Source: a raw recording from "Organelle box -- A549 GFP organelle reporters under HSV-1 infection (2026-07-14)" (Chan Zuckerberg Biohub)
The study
Live A549 human lung adenocarcinoma cells, each well carrying one GFP-tagged organelle marker, are left uninfected or infected with mCherry-tagged herpes simplex virus 1 at MOI 3 and imaged every 3 h on a spinning-disk confocal.

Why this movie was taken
It is one uninfected control field (18 control and 32 infected fields were filmed with this marker), not chosen for what it shows. Top left: GFP-tagged EDC4, listed as a P-body marker; the name is doubtful, since the pattern matches ATG101 (autophagosome formation sites) on other plates, so lines may have been swapped. Top right: label-free phase, one plane. Bottom left: viral mCherry channel, one plane; no virus was added here. Bottom right: Hoechst (DNA), one plane. Seven frames, at 0, 3, 6, 9, 12, 15 and 18 h after virus was added to the infected wells; 0.351 µm per pixel. GFP is a maximum projection that may not span the cells' whole depth. Fluorescence is shown at gamma 0.7 with fixed contrast and can saturate; bleaching, drift and focus are uncorrected. Cells can move, divide or detach unseen between frames.

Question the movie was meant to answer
How do the GFP marker's distribution, the cells and their nuclei look over 18 h without infection, as a comparison for infected wells?

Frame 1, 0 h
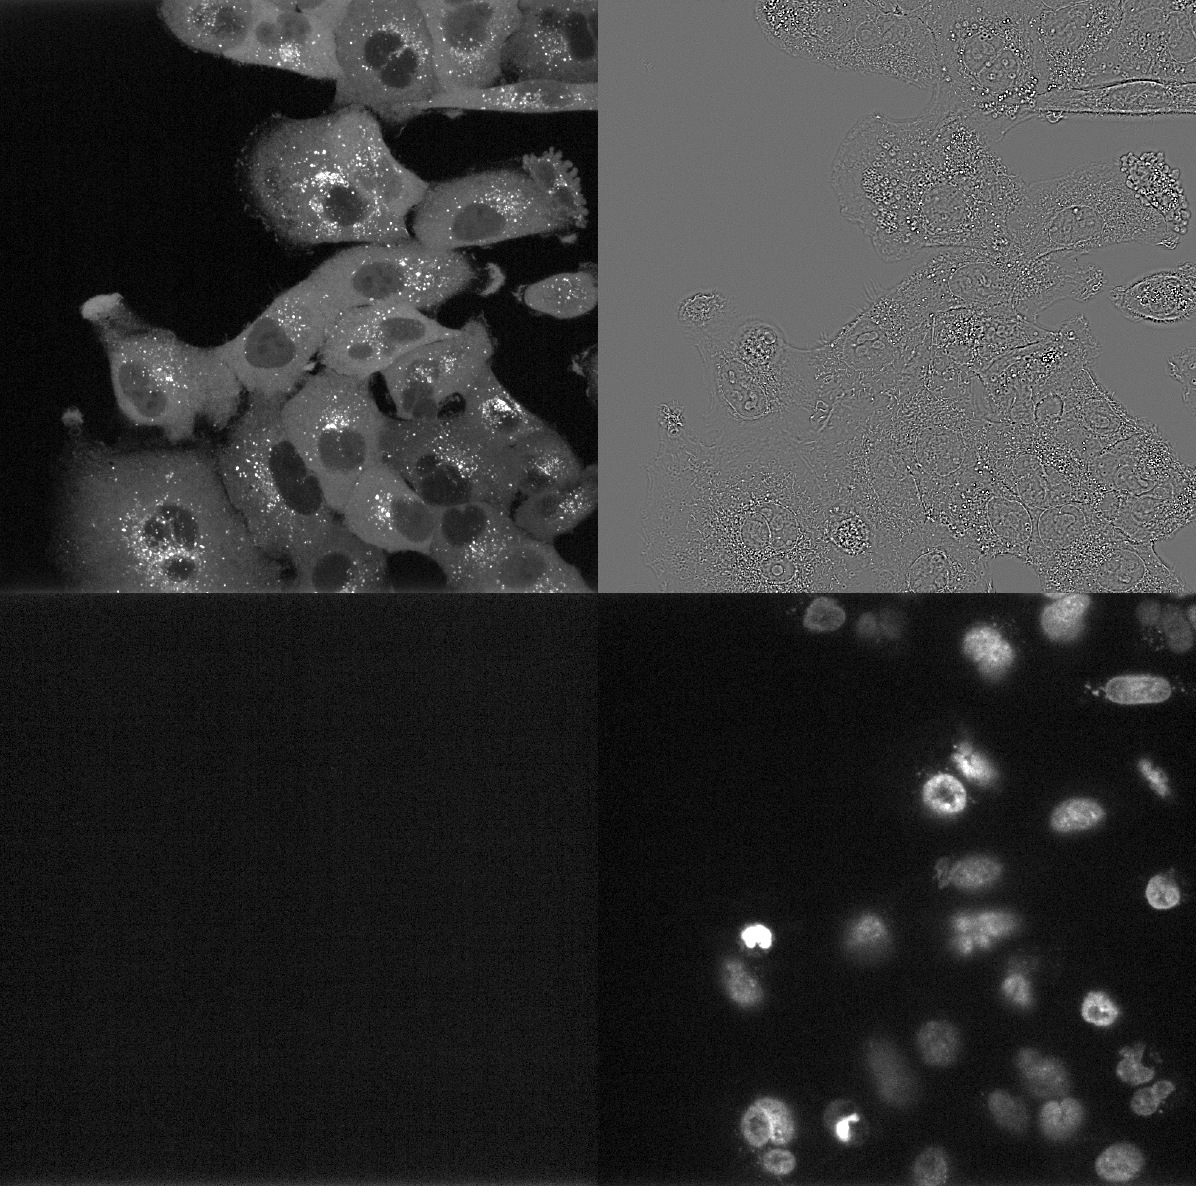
These are A549 lung carcinoma cells, an adherent epithelial line, carrying a GFP-tagged protein whose identity is uncertain. EDC4 would mark P-bodies, cytoplasmic condensates where mRNAs are decapped or stored; ATG101, part of the ULK1 complex, would mark sites where autophagosomes begin. Both exchange between a soluble cytosolic pool and puncta, so the balance between the two reports RNA metabolism or autophagy. HSV-1 is known to alter both; this uninfected field shows how far they drift without virus.

The cells form a loose island with a free edge, spread thin enough to show granular cytoplasm in phase. The tagged protein fills the cytosol and is largely excluded from nuclei. Many cells also carry dozens of puncta, often crowded beside the nucleus, which fits autophagy-related sites at least as well as the usually sparser P-bodies, but cannot settle the name.

The population is already heterogeneous: nuclei vary in size and lobing, and the broad cell at the lower left seems to hold more than one. Two intensely condensed DNA masses match rounded, granular bodies, probably apoptotic cells lying on or engulfed by neighbours. Another cell is blebbing around a compact DNA strip, perhaps also dying. Viral mCherry is absent, so these deaths are background.

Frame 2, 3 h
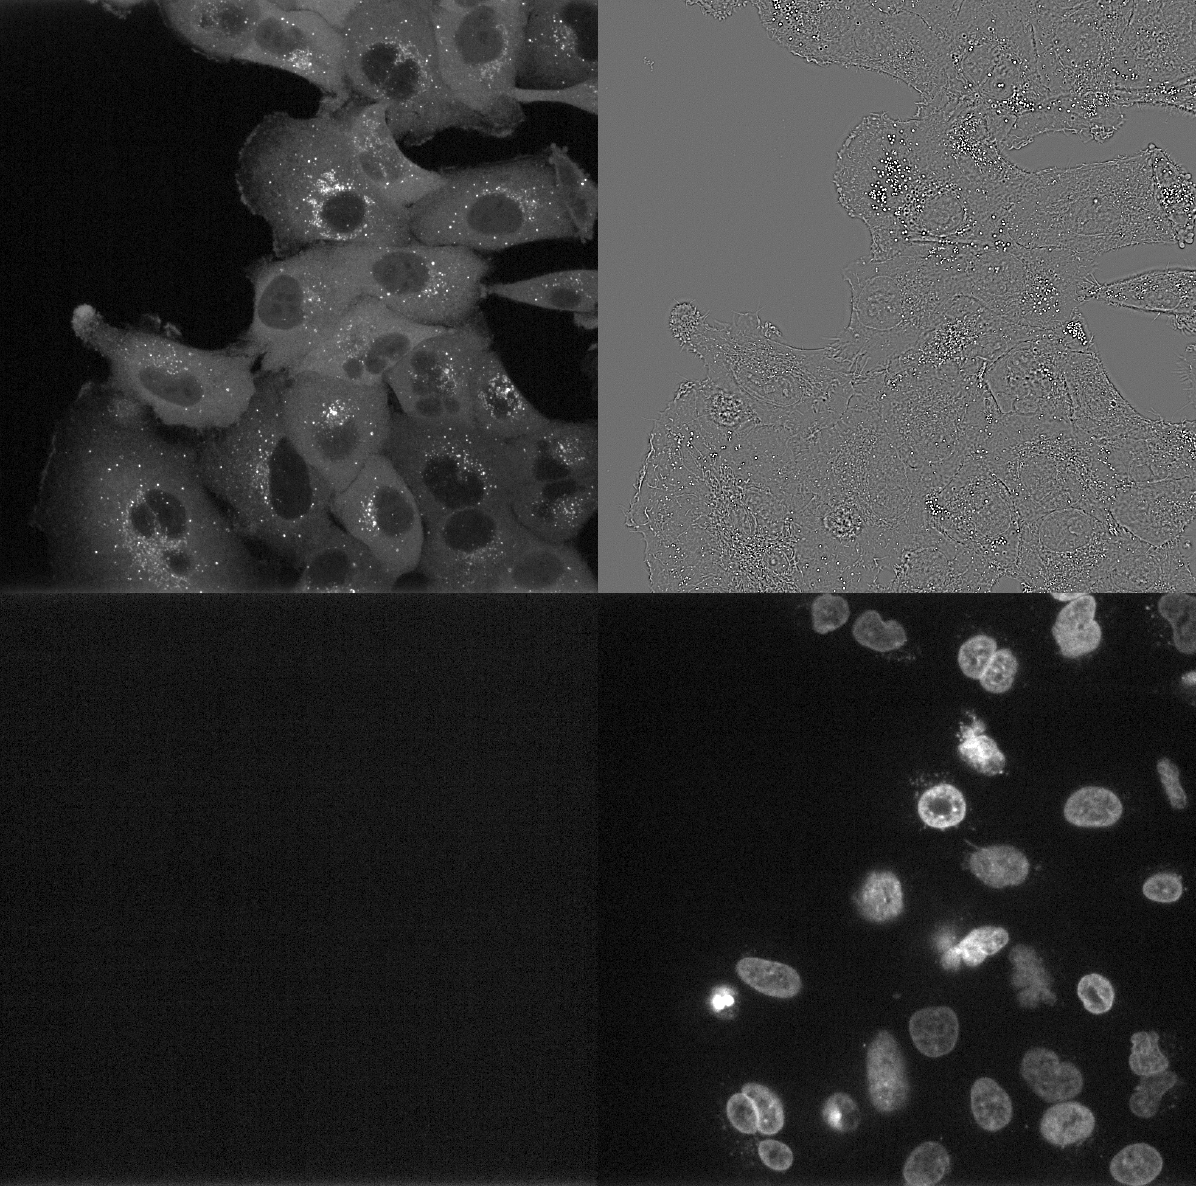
The island is spreading and migrating into open space, as uninfected epithelial cells do at a free edge. The broad multinucleate cell has pushed its margin outward as a thin lamella. The cell above it is drawn out, keeping a bulbous tail, probably a slow-releasing adhesion. At the far edge, a compact oval cell has become a tapered spindle reaching the island. Probably, actin-driven protrusion and new adhesions flatten these cells.

The blebbing cell has resorbed most of its blebs, and its DNA strip is now a smoother, narrow nucleus, so the blebbing has not yet ended in death. The corpse beside the drawn-out cell now lies about 25 µm away, at the margin of the multinucleate cell and still in its granular body: it has slid over its neighbours or been carried by them. Both condensed DNA masses look dimmer, but the nuclei are sharper, so a changed focal depth could explain this.

The tagged protein keeps its cytosolic pool and perinuclear puncta, yet both weaken across the island. Bright puncta per cell-covered area fall by about 45% and the cytosol by about a quarter, while that area grows only 6%, so spreading alone does not dilute them. Two other uninfected fields lose about 35% of their puncta in the same interval, so this belongs to the start of the experiment, not to virus; changed assembly, cell flattening or sampling depth could cause it, and the marker's name stays unsettled.

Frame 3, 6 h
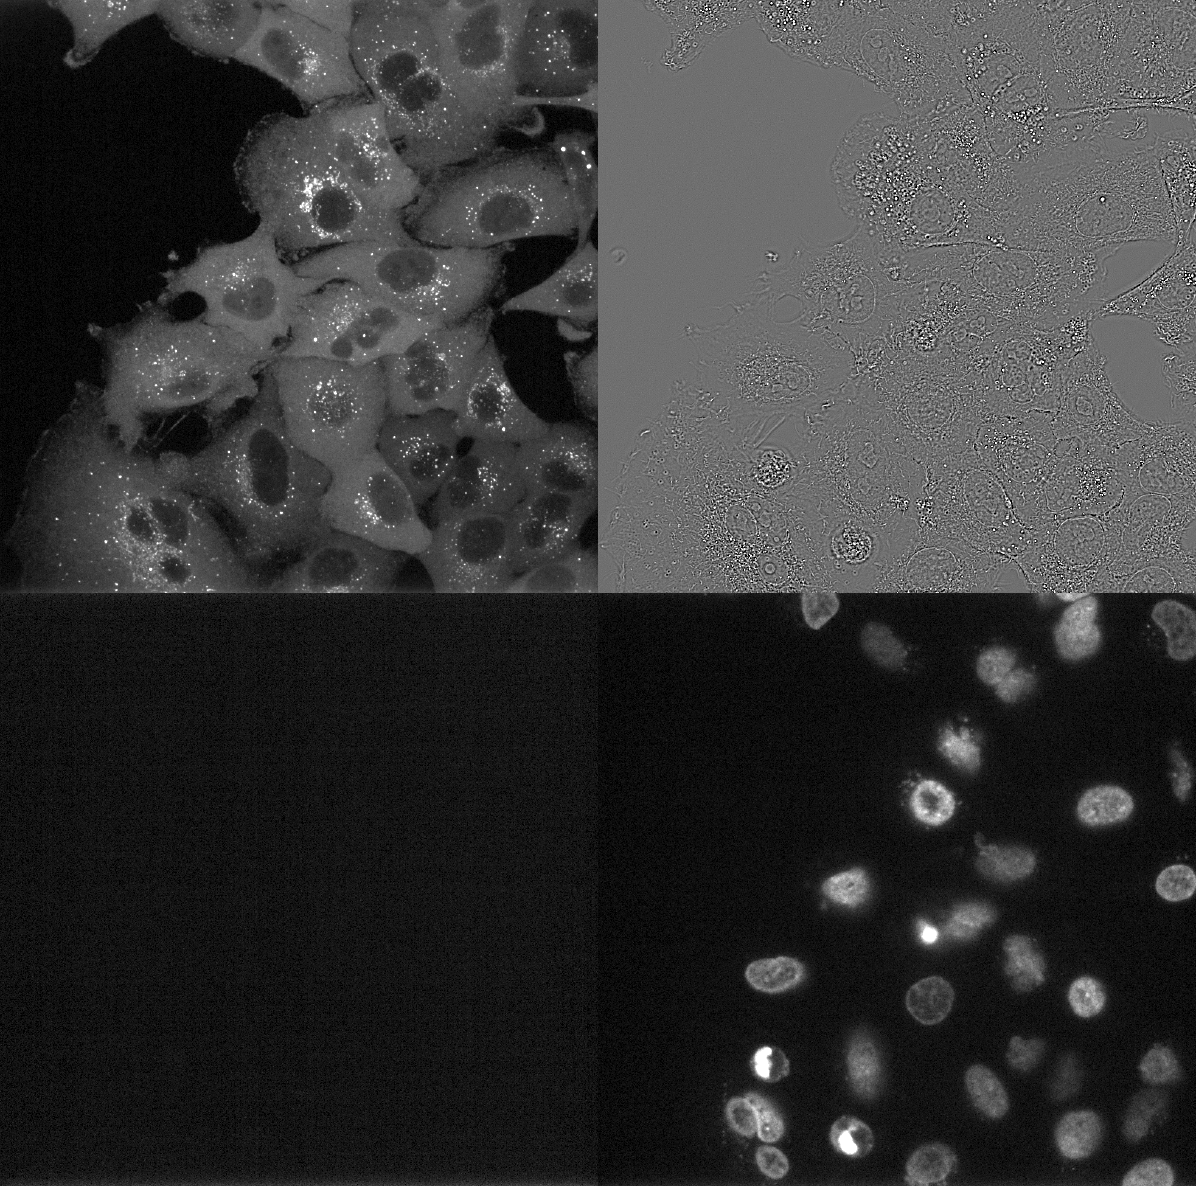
The island keeps spreading while its edge cells rebuild their attachments, all without virus. The drawn-out cell has withdrawn its bulbous tail and widened, and thin strands, probably retraction fibres, now span a gap where it has pulled from the broad multinucleate cell. Its upper neighbour has sent an arm outward that meets it and encloses a small bare space.

In the crowded interior at the lower right, one large cell with a bilobed nucleus seems to have been replaced by two smaller cells with separate nuclei. Division is likely, since mitosis fits within 3 h, but no mitotic stage was caught.

The travelling corpse has moved another 25-30 µm and now lies beside the multinucleate cell's nuclei. Both dying bodies are bright again, their DNA packed against one side, and a third compact mass sits beside a nucleus where there was only haze. Because many nuclei have meanwhile blurred, focus probably explains much of this change in brightness.

The tagged protein remains cytosolic and punctate. Puncta are more numerous in the retracted cell and recover slightly across the island, though well short of their density at the start, so the earlier decline has stopped without reversing.

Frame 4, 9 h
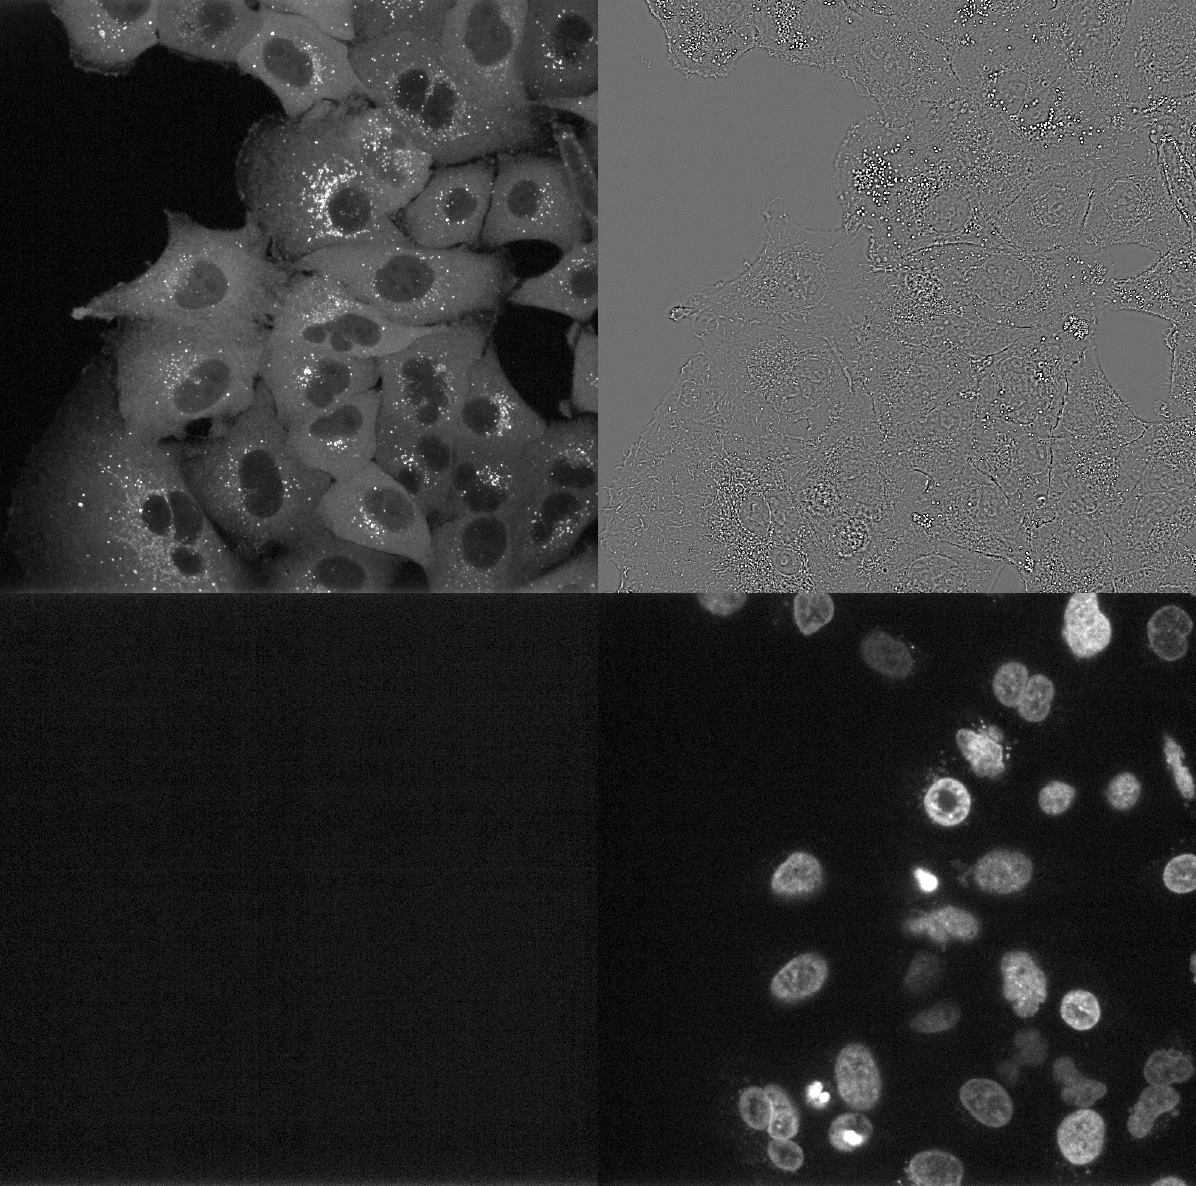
The island has kept proliferating. Two cells that each had one nucleus at 6 h are now side-by-side pairs with smaller nuclei: one on the right of the island, where a straight new boundary separates the two, the other in the centre. Mitosis was missed between frames, but division is the best explanation. Both pairs keep the cytosolic pool and puncta near their nuclei, so whatever division does to these structures, they are present within 3 h.

At the free edge, the cell that had sent out an arm has spread over its small bare space and trails a bulb-tipped process. The fibre-spanned gap below has nearly closed, probably through lamellar spreading.

The left dying body has shifted, its DNA now split into several dense lumps, which fits ongoing apoptotic breakdown. The third mass has moved away from its neighbouring nucleus, together with a granular body, supporting a separate corpse, possibly engulfed. Viral mCherry remains absent.

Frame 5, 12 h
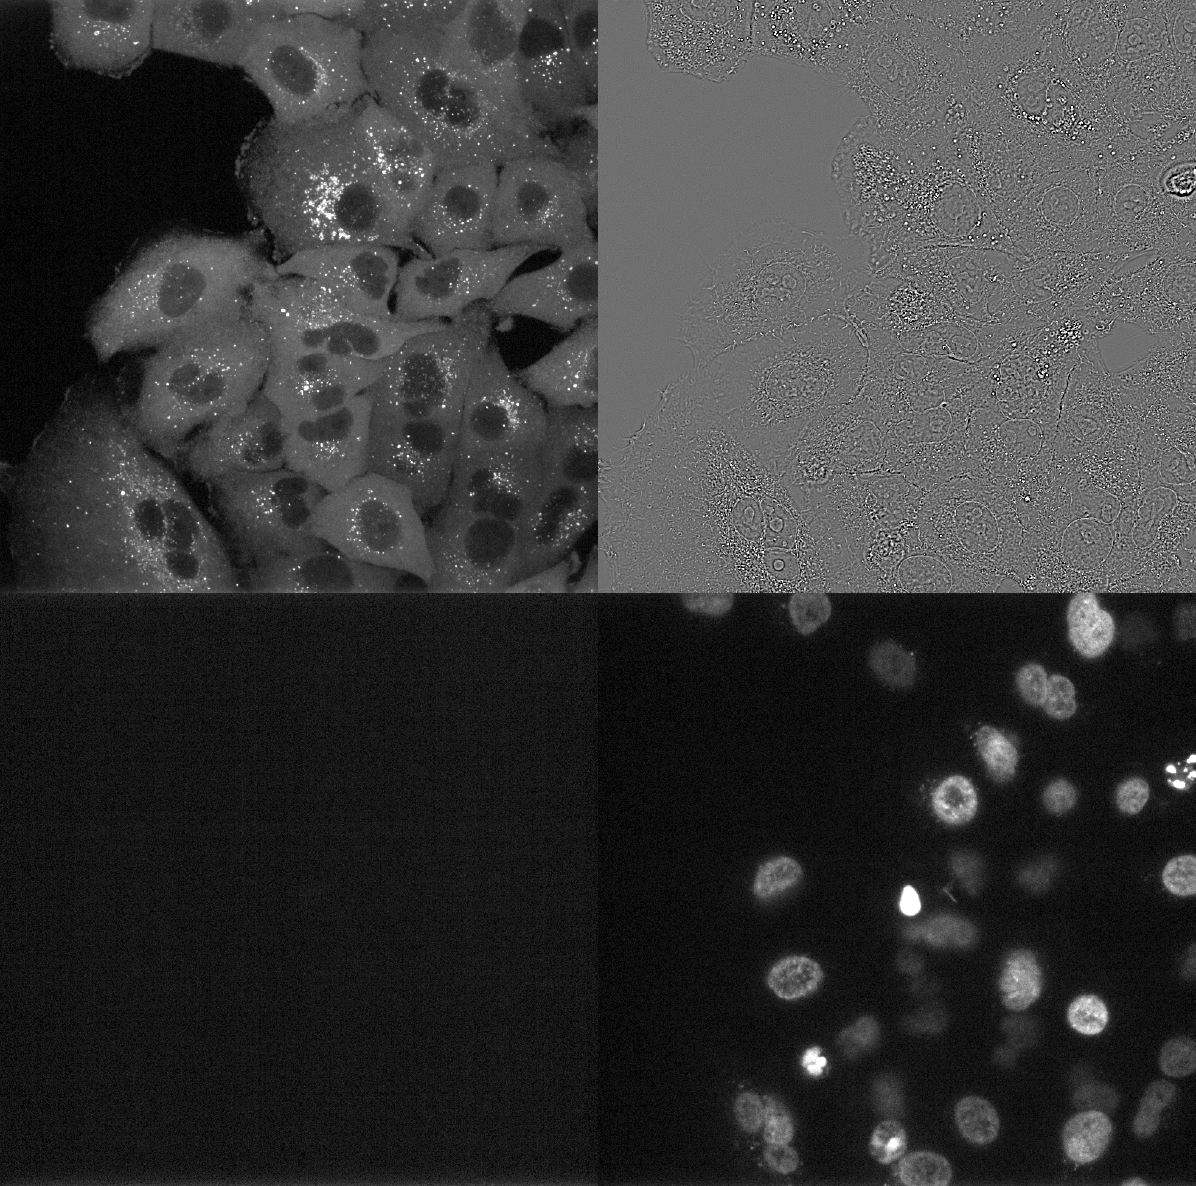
A cell at the island's right side has died by apoptosis, without virus. Where a narrow nucleus lay at 9 h, the DNA is now in several intensely condensed lumps inside a rounded, refractile body, which fits caspase-driven nuclear fragmentation and shrinkage within 3 h. If this is the cell that was blebbing at the start, its recovery was only temporary. Its spindle of tagged cytoplasm is gone, either leaked or lifted out of the projection.

Proliferation outpaces this loss: a central cell and one beside the broad multinucleate cell have each been replaced by two cells with smaller, dimmer nuclei, probably by division. All four keep puncta.

At the free edge, the migrating cell has withdrawn its bulb-tipped process and spread a rounded lamella. A cleft separates its lower neighbour from the multinucleate cell, so edge contacts remain unstable. The older corpses persist, shifting among their neighbours. Puncta are coarser in the binucleate-looking edge cell, but not across the island.

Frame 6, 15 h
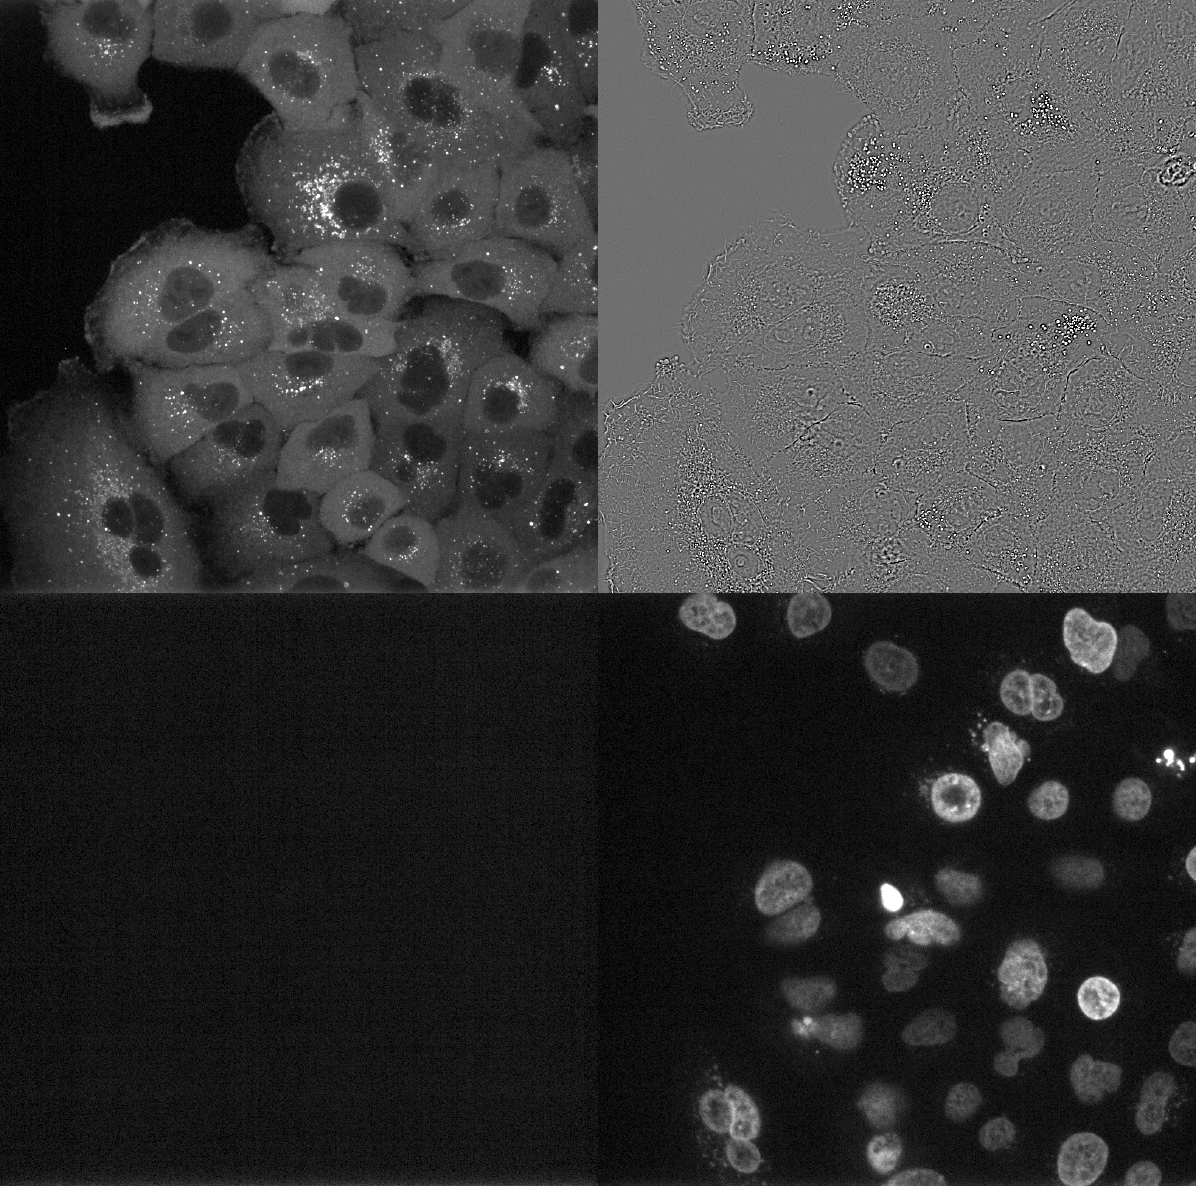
The island keeps proliferating and closing its own gaps. In the lower interior, one cell with a single broad nucleus has become two small, rounded neighbours, each with a smaller nucleus and perinuclear puncta, so a missed division is likely. At the free edge, a second nucleus now shares the migrating cell's outline. It is probably a daughter of the lower neighbour: that cell's remaining nucleus has lost well over half its DNA signal while most nuclei sharpened, the newcomer carries a similar amount, and it has its own puncta cluster and a line in phase separating it from the migrating cell's nucleus. Overlapping daughters fit best, although binucleation is not excluded.

Spreading has filled the bare spaces on the right, while an upper edge cell has pushed out a new ruffled protrusion. The multinucleate cell has shifted its nuclei about 12 µm outward, with its rear margin following.

The left corpse's DNA is reduced to a few faint lumps beside a nucleus although many nuclei are sharper, so digestion is now plausible. The other original corpse has also lost part of its dense core, whereas the teardrop mass remains dense. Hoechst specks near some nuclei, close to the tagged clusters as at earlier times, could be lysosomal dye or mitochondrial DNA. The edge cell's puncta look finer, so their coarsening did not persist.

